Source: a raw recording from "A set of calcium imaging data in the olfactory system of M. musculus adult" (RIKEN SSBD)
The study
In vivo two-photon GCaMP imaging (variant not recorded) of adult mouse sensory neurons, their axon terminals, and mitral/tufted cells. The collection was made to compare activity during different nasal airflows and during odors at several dilutions.

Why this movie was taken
It is one trial of that comparison, olfactory bulb mitral/tufted cells (dendrites in glomeruli, inferred) with benzaldehyde 1:1000 and one artificial sniff per 0.6 s (both inferred). Both panels show the same 509 x 24 µm strip, 0.66 µm per pixel. Top: gray fluorescence. Bottom: dF/F against the 41-46 s mean; black no change, red +30%, yellow +80%, white +150% or more, blue -25%, cyan -50%. Frames are 0.106 s apart, each the mean of 3 scans, covering 41.0-60.8 s of a 315 s recording. Odor onset, about 48 s (first of six presentations), is inferred; no stimulus or breathing trace exists. The map is blurred (4 µm), detector offset is not subtracted, and motion and bleaching are uncorrected.

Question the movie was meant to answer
Does fluorescence in the strip change with the odor or with the airflow cycle, and if so where, when and in which direction?

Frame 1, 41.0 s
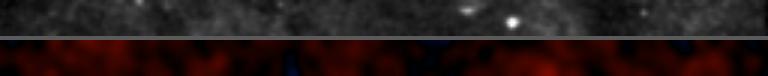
The strip probably crosses several glomeruli, where olfactory sensory axons expressing the same receptor release glutamate onto the apical tufts of mitral and tufted cells. Periglomerular and short-axon cells shape that input through inhibition. GCaMP reports calcium entering these dendrites through synaptic receptors and voltage-gated channels, so it follows spiking and depolarisation indirectly and with a lag. From other work, many sensory neurons also respond to the mechanical force of airflow, and mitral/tufted cells can lock to each sniff even without odor. The trial asks how benzaldehyde adds to, or suppresses, any such airflow-driven rhythm.

About 7 s before the inferred odor onset, the tissue is at its resting level of activity. Dim, mottled fluorescence fits a dense neuropil of fine processes, broken by darker gaps that may be glomerular borders or vessels. One compact profile roughly 10 µm across is far brighter and could be a small soma or a thick dendrite cut end-on. Calcium signal sits modestly above the 41–46 s mean in broad patches along much of the strip, with only tiny spots below it. That could be the high phase of a shared airflow-locked fluctuation, but bleaching, motion or noise could also do this, and one frame cannot separate them.

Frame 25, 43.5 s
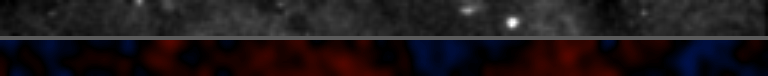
Mitral/tufted dendrites are already cycling well before the odor, probably because airflow drives the sensory axons that excite them. In neuropil just beside the compact bright profile, calcium signal peaks near 41.1, 41.7, 42.3, 42.8 and 43.5 s, with troughs about 0.3 s after each of the first four. Steps of 0.5–0.7 s fit the inferred 0.6 s sniff, and such regular reversals rule out bleaching as the cause and make noise unlikely.

The swing runs about 15–20% above and below the mean here, perhaps one strongly airflow-sensitive glomerulus. In other work, respiration-locked activity in the bulb is attributed mainly to the pressure sensitivity of olfactory sensory neurons (PMC8007577). Tissue on the profile's other side changes only a few percent and tends to move out of step, which could reflect a different sniff phase or local inhibition. The bright profile keeps its place, arguing against sideways shifts, though axial tissue motion could still contribute.

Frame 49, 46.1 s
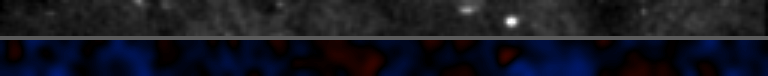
Before the inferred odor onset, one airflow-sensitive patch is being driven repeatedly, probably by its sensory axons. Calcium signal in the neuropil beside the bright profile peaks at 44.1, 44.7, 45.2 and 45.9 s and sinks about 20% below its mean at 43.9, 44.4, 45.0 and 45.7 s, a steady cycle close to 0.6 s; at 46.1 s it is already falling from the last peak. Its roughly 70 µm extent fits a glomerulus, whose median effective diameter in young adult mice is about 78 µm (PMC12686850). Peaks vary from under 10% to about 20%, so drive probably differs between sniffs. In the matching continuous-airflow recording the same patch shows no 0.6 s rhythm, which favours pulsed airflow as the pacemaker.

Elsewhere swings are weaker. Tissue farther along, beyond a quieter zone, follows in phase at less than half the size, while the quieter zone next to the bright profile moves by only about 2%, offset by roughly a third of a cycle. A phase offset is likelier than simple mutual inhibition.

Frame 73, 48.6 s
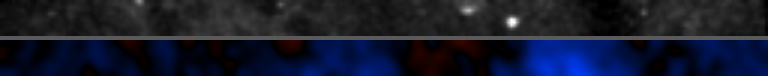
Airflow still dominates mitral/tufted activity across the inferred odor onset, with no clear benzaldehyde response yet. In the neuropil beside the bright profile, calcium signal peaks at 46.5, 47.1, 47.7 and 48.3 s, each about 10–20% above its mean, and falls about 15–20% below at 46.8, 47.5, 48.0 and 48.6 s. The 0.6 s cycle therefore runs through 48 s without a change in period, and the 48.6 s trough is no deeper than earlier ones, so nothing here suggests early odor-evoked inhibition.

Two other glomerulus-sized patches, one beyond the dark gap and one farther along the opposite side, brighten modestly at 47.4 s while the main patch is low, and all three are high near 47.7 s. The patch beyond the gap shows little 0.6 s rhythm before the odor and had a similar small rise near 44.1 s, so its bout may be spontaneous or reflect different input rather than another sniff phase. The rise predates 48 s, so odor cannot be credited unless onset was earlier.

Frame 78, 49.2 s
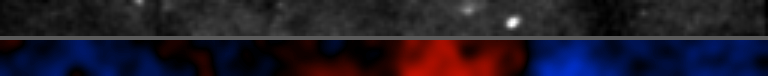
The strongly airflow-sensitive glomerulus completes another cycle, and the neighbouring tissue gives the first plausible odor response. In the main patch, calcium signal climbs from about 20% below its mean at 48.6 s to about 15% above at 48.9 s, then falls to about 15% below by 49.2 s, keeping its sniff-like pace. The other airflow-following tissue and the patch beyond it peak together with this cycle or about 0.1 s later, consistent with small differences in sniff phase.

Across the bright profile, dendrites that were slightly low at 49.0 s rise by about 15–20% on average, and 30% in places, by 49.2 s, over some 85 µm. This is their strongest rise so far, and could be benzaldehyde-driven glutamate release reaching that glomerulus first. It also comes while the airflow-sensitive patch is falling, so it is not the shared rhythm. The bright profile looks distorted in this frame, so tissue motion may contribute. Repetition, or further growth, would favour odor.

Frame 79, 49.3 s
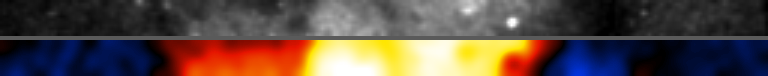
Mitral/tufted dendrites across several adjoining glomeruli now fire together, almost certainly the first strong benzaldehyde response. Within one 0.1 s frame, calcium signal rises over roughly 250 µm. The tissue that led at 49.2 s climbs from about 30% to 80–150% above its mean, while the neuropil next to it, near its mean a frame ago, reaches or exceeds 150%; a third patch beyond rises only about 30–60%. These steps in strength and timing fit separate glomeruli whose receptors differ in benzaldehyde sensitivity. So steep a rise suggests synchronous glutamate release from sensory axons and bursts of mitral/tufted spiking, probably as one sniff delivers the odor.

The strongly airflow-sensitive glomerulus stays about 20–25% low, so odor selects a different group; its trough could be sniff phase or lateral inhibition. Raw fluorescence brightens too, while the bright profile is compact and in place, so motion is now an unlikely cause of the 49.2 s rise.

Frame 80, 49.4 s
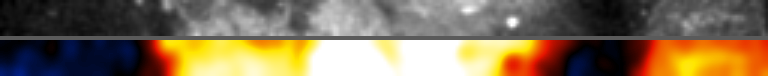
The benzaldehyde response now recruits a separate glomerulus, in dendrites beyond the dark gap. At 49.3 s this tissue was slightly below its mean; one frame later calcium signal is about 50–80% above it over some 80 µm, and fine processes brighten in the raw fluorescence. The airflow-sensitive patch in between stays near or slightly below its mean, so excitation is not simply spreading sideways. Separate sensory inputs with different latencies probably explain the 0.1–0.2 s lag, through lower receptor sensitivity or later odor arrival.

The earlier responders keep rising: the core is at or above 150%, the top of the map, and the third patch has roughly doubled to about 80–130%, so its weaker value at 49.3 s partly reflected lateness. The airflow-sensitive patch is less negative, as its 0.6 s cycle predicts, which favours sniff phase over sustained inhibition. Tissue at the opposite end stays slightly low, so recruitment remains selective.

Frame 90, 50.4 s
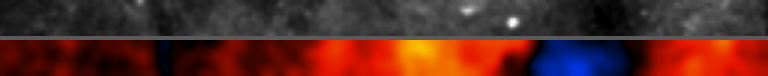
Benzaldehyde excitation peaks in the late glomerulus, repeats in a second pulse, then ebbs. Beyond the dark gap, dendritic calcium passes 150% above its mean at 49.5–49.7 s, falls to about 65% at 49.9 s, rebounds to nearly 100% at 50.0–50.1 s and is near 30% now. So strong a peak makes low receptor sensitivity a weak explanation for its delay; later input fits better.

The core dips at 49.7–49.8 s and returns to nearly 140% at 49.9 s, keeping its lead, while the third patch halves, holds briefly near 70%, then drops to 10%. Sniffs could pace this pair of pulses, but a similar pair about 0.6 s apart appears under continuous airflow, so pulsed odor delivery or a circuit rhythm is possible too.

The airflow-sensitive patch still peaks at 49.6 and 50.1 s and is about 20% low now. Its trough near 49.9 s only reaches its mean, so weak extra drive, or stray light from its neighbours, adds to it. As responders fade, tissue at the opposite end begins to rise, to about 8%.

The core has fallen to 30–50%, quick for many GCaMPs, so axial movement could contribute.

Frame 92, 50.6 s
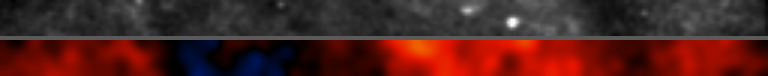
Sniff-driven input continues as the benzaldehyde response fades, and the airflow-sensitive glomerulus starts another upswing. Its calcium signal climbs from about 20% below the mean at 50.4 s to just above the mean at 50.5 s and about 25% above by 50.6 s, with fine dendrites brightening in raw fluorescence. This new rise, about half a second after its last peak, argues against sustained inhibition as the cause of the trough.

The odor responders decay at different rates. The third patch, down to about 10% at 50.4 s, is back at its mean or slightly below. The adjoining half of the core falls from about 30% to under 10%, while the core's leading half, beside the bright profile, holds near 50% at 50.5 s, up to 80% in places, before dropping to about 30%. That small plateau comes 0.6 s after the core's 49.9 s peak, so it could be a weakened third pulse, though one frame is thin evidence. The late glomerulus sinks to 15–20%. Tissue at the opposite end, silent during the response, climbs to about 14%, perhaps released from inhibition or driven late. These opposing changes argue against whole-field motion.

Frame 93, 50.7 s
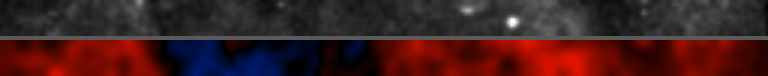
The core glomerulus loses most of its remaining benzaldehyde response, while the airflow-sensitive glomerulus beside it stays at the top of its cycle. In the core's leading half, calcium signal falls from about 30% to 15% above the mean, and raw fluorescence dims with it; its other half is back near its mean. The airflow-sensitive patch holds near 25%, so its sensory drive probably persists as input to the core lapses. This divergence argues against whole-field motion, and the bright profile remains in place, though local axial movement could still add to so quick a fall.

The third patch, which was more than doubled in brightness about a second ago, is now slightly below its pre-odor mean, by 5–10%. Because this tissue was itself strongly excited, recurrent inhibition or a pause in sensory release is a more natural explanation than inhibition of a bystander, although a sniff trough would look the same. The late glomerulus falls to about 12%. Tissue at the opposite end is about 15% high, its largest rise so far.

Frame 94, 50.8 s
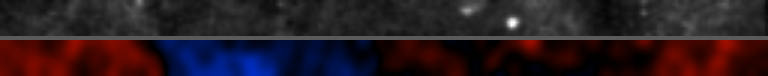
The airflow-sensitive glomerulus passes its peak and enters the next downswing, probably as the sensory drive from this sniff ends. Its dendritic calcium drops from about 25% above the mean to within roughly 5% of it in one frame, and raw fluorescence dims too. The peak at 50.6–50.7 s follows the one at 50.1 s by about 0.5–0.6 s, so the rhythm continues after the odor response.

The core's benzaldehyde response is gone: its leading half is only a few percent above its mean and its other half just below. The third patch sinks to about 10% below its mean, and 15–20% at its center, so the tissue that was excited slightly later than the core is now the most depressed. That undershoot could be post-odor inhibition, reduced release from its sensory axons, or a sniff trough; recovery within the next cycle would favor the trough. The late glomerulus and the opposite end stay 10–12% high, and the bright profile is steady, arguing against uniform whole-field motion.

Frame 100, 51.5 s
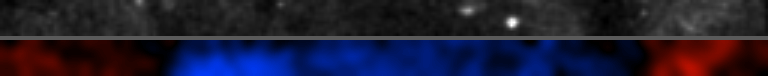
Mitral/tufted dendrites that were excited by the odor now stay suppressed while the airflow-sensitive glomerulus keeps cycling. By 51.0 s the core's calcium signal has slipped below its mean, and both halves are roughly 10% low by 51.5 s. The third patch is deepest, about 15% low across its width and 20% at its center. The suppressed area matches the area that had responded, rather than silent tissue beyond it.

The airflow-sensitive glomerulus bottoms near 15% low at 51.0 s, peaks about 15–20% high at 51.3 s, 0.6 s after its last peak, and is falling again by 51.5 s. The depressed tissue failed to recover over a full cycle, which now favors sustained post-odor suppression over a sniff trough. Recurrent granule or periglomerular inhibition, calcium-activated potassium currents, or reduced sensory input could produce it. The late glomerulus stays mostly 10–17% high, with a brief dip at 51.4 s, so responders do not all undershoot. The opposite end's rise is subsiding, from about 12% to 6%, and a general loss of signal is unlikely.

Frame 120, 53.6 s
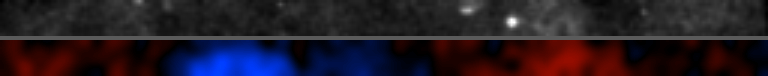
Post-odor suppression persists in the third patch and the core's adjoining half, lifts in the core's leading half, and lingering excitation in the late glomerulus winds down. The third patch's dendritic calcium stays about 15% low, over 20% at its center, through several sniff cycles, with its edges unchanged. Such persistence supports sustained suppression of tissue that had been strongly excited; the fixed spots at its border hold their place, so sideways drift is excluded but slow axial drift is not. In other work, suppressed mitral/tufted calcium signals were nearly always matched by reduced glutamate input (PMC8059884), which makes a lapse in sensory drive a good candidate.

The core's leading half is about 12% low until 52.8 s, then comes back near its mean, dipping again at 53.3–53.4 s. Its other half stays about 10% low.

The airflow-sensitive glomerulus keeps its 0.6 s cycle, peaking at 51.8, 52.5 and 53.1 s and high again at 53.6 s. The late glomerulus brightens once more at 51.7 s, to about 30%, then weakens unevenly to near its mean at 53.6 s.

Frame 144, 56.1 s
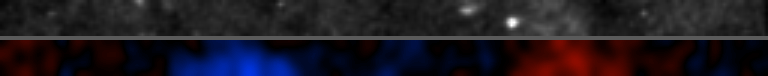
The late glomerulus still has bouts of activity, while the third patch stays suppressed. Beyond the dark gap, dendritic calcium is mostly within 10% of its mean but rises to about 16% at 54.9 s, 25% at its strongest point, is back by 55.2 s, and reaches about 10% again at 55.9 s. My suggestion that its residual drive was ending at 53.6 s was premature. Similar small bouts at 44.1 and 47.7 s, before any odor response, make spontaneous bursting at least as likely as delayed odor input.

The airflow-sensitive glomerulus peaks near 53.7, 54.2, 54.9, 55.5 and 56.0 s, an unbroken 0.6 s drive. The third patch eases slowly, from about 15% below its mean to 10–12%, and is lower in this rhythm's troughs than at its peaks. Five seconds of depression make a brief burst of inhibition unlikely; lasting inhibition, reduced sensory drive or local axial drift remain possible. The core's other half also eases, to about 6–7% low on average, while its leading half is back at its mean.

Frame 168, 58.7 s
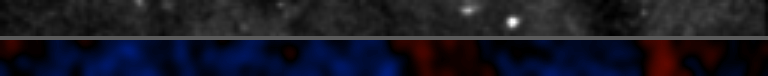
Suppression in the third patch keeps easing, while the airflow-sensitive glomerulus holds its sniff rhythm. The third patch's dendritic calcium climbs from about 14% below its mean at 56.4 s to 5–6% below by 58.7 s, and its center from nearly 20% to under 10% below. At 58.7 s it no longer stands out, partly because its neighbours are in a shared low phase. So gradual a return suggests that lasting inhibition is fading or sensory drive is returning, though slow axial drift could reverse in the same way.

The airflow-sensitive glomerulus peaks near 56.7, 57.3, 57.8 and 58.5 s and falls about 15–20% low between, keeping its 0.6 s cycle. The core's other half dips at those same troughs and nearly recovers at the peaks, whereas the leading half is slightly above its mean, most so in the troughs. The leading half's recovery is therefore genuine, with a different sniff phase. The late glomerulus has one more small bout at 57.5–57.6 s, about 10% on average.

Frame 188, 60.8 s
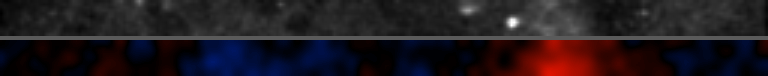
Mitral/tufted activity has largely returned to its airflow-driven rhythm, with no benzaldehyde excitation left. In the airflow-sensitive glomerulus, dendritic calcium peaks near 59.0, 59.6 and 60.3 s, sinks about 15–20% low at 59.4, 60.0 and 60.6 s, and is rising again, more than 20% above its mean in places, at 60.8 s. Both the 0.6 s period and the size match its pre-odor cycles, so odor has not lastingly weakened this drive.

Suppression in the third patch is now slight. It averages about 6% below its mean, touching the mean at the 59.1 s peak and sinking to about 9% below in the shared troughs. Compared with about 15% soon after the response, this is real recovery, nearly but not quite complete; fading inhibition, returning input or axial drift remain possible.

The core's other half follows the airflow-sensitive rhythm weakly, while the leading half is a few percent high in its troughs, so its sniff phase probably differs. The late glomerulus and the opposite end show only weak fluctuations.

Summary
Sensory axons excite mitral/tufted dendrites in glomeruli, local inhibitory cells shape that drive, and GCaMP reports the resulting calcium with a lag. From 41 s, one roughly 70 µm patch, probably a glomerulus, swung about 15–20% above and below its mean every 0.60 s, matching the inferred sniff. It did so before, during and after the odor response.

At 49.2 s the leading half of the core, next to that patch, began to rise. By 49.3–49.4 s both halves of the core exceeded 120%, with a third patch about 0.1 s behind. A separate late territory beyond the dark gap joined at 49.4 s and passed 150% at 49.5–49.7 s. A second pulse followed at 49.9–50.1 s, then all faded. As they faded, tissue at the opposite end, silent until then, rose about 15% for roughly a second. From 51 s the core and third patch lay below their means. The core's leading half recovered by about 53–54 s; the third patch stayed about 15% low and eased slowly to about 6% low by 60 s. The late territory instead stayed high, with irregular bouts until about 57.6 s.

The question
Largely yes. Fluorescence rises strongly about 1.2 s after the inferred odor onset, in the core, third patch and late territory (49.2–50.6 s). The core and third patch then fall below baseline, and the third patch stays lowest for longest. These are the same dendrites that had been excited, not neighbours beyond them. The airflow-sensitive patch follows a 0.6 s cycle throughout, joined weakly by the core's other half. In the matching continuous-airflow recording of the same strip, the odor rise, its order and the lasting dip in the third patch recur, but the 0.6 s rhythm is absent. This supports periodic airflow here and airflow as the source of the rhythm. It also argues against random drift as the cause of the dip. Sideways movement is negligible, but axial movement linked to the airflow is not excluded. With no stimulus or breathing trace and no odor-free trial, benzaldehyde remains an inference.

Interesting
1. Responders start in sequence: core, third patch about 0.1 s later, late territory about 0.2 s after the core's first rise. The order repeats under continuous airflow, so the phase of an airflow pulse is unlikely to set it; receptor kinetics or odor arrival could. The two odor pulses also recur there, so sniffing need not pace them; the odor may itself be pulsed. The order is clear, its cause uncertain. Test: record odor concentration at the nose, vary dilution, and image sensory axons too.

2. The airflow-sensitive patch keeps its rhythm beside a huge odor response, and afterwards returns to the same size. Its troughs are shallower during the response, and under continuous airflow it brightens briefly by up to about 50%, so it may not ignore benzaldehyde; stray light from neighbours could mimic this. Moderately sure that mechanical and odor drive are weighted differently between glomeruli. Test: stop airflow, vary its rate, add a calcium-independent reference dye.

3. The third patch swings from more than doubled to about 15% below baseline and takes some 9 s to recover most of the way, while the late territory shows no undershoot. Recurrent inhibition, potassium currents or reduced sensory release could explain it. In other work, suppressed mitral/tufted signals usually accompany reduced glutamate input (PMC8059884), favouring the last. The dip is well supported, its mechanism is not. Test: image glutamate and calcium together, with motion correction and local GABA receptor block.

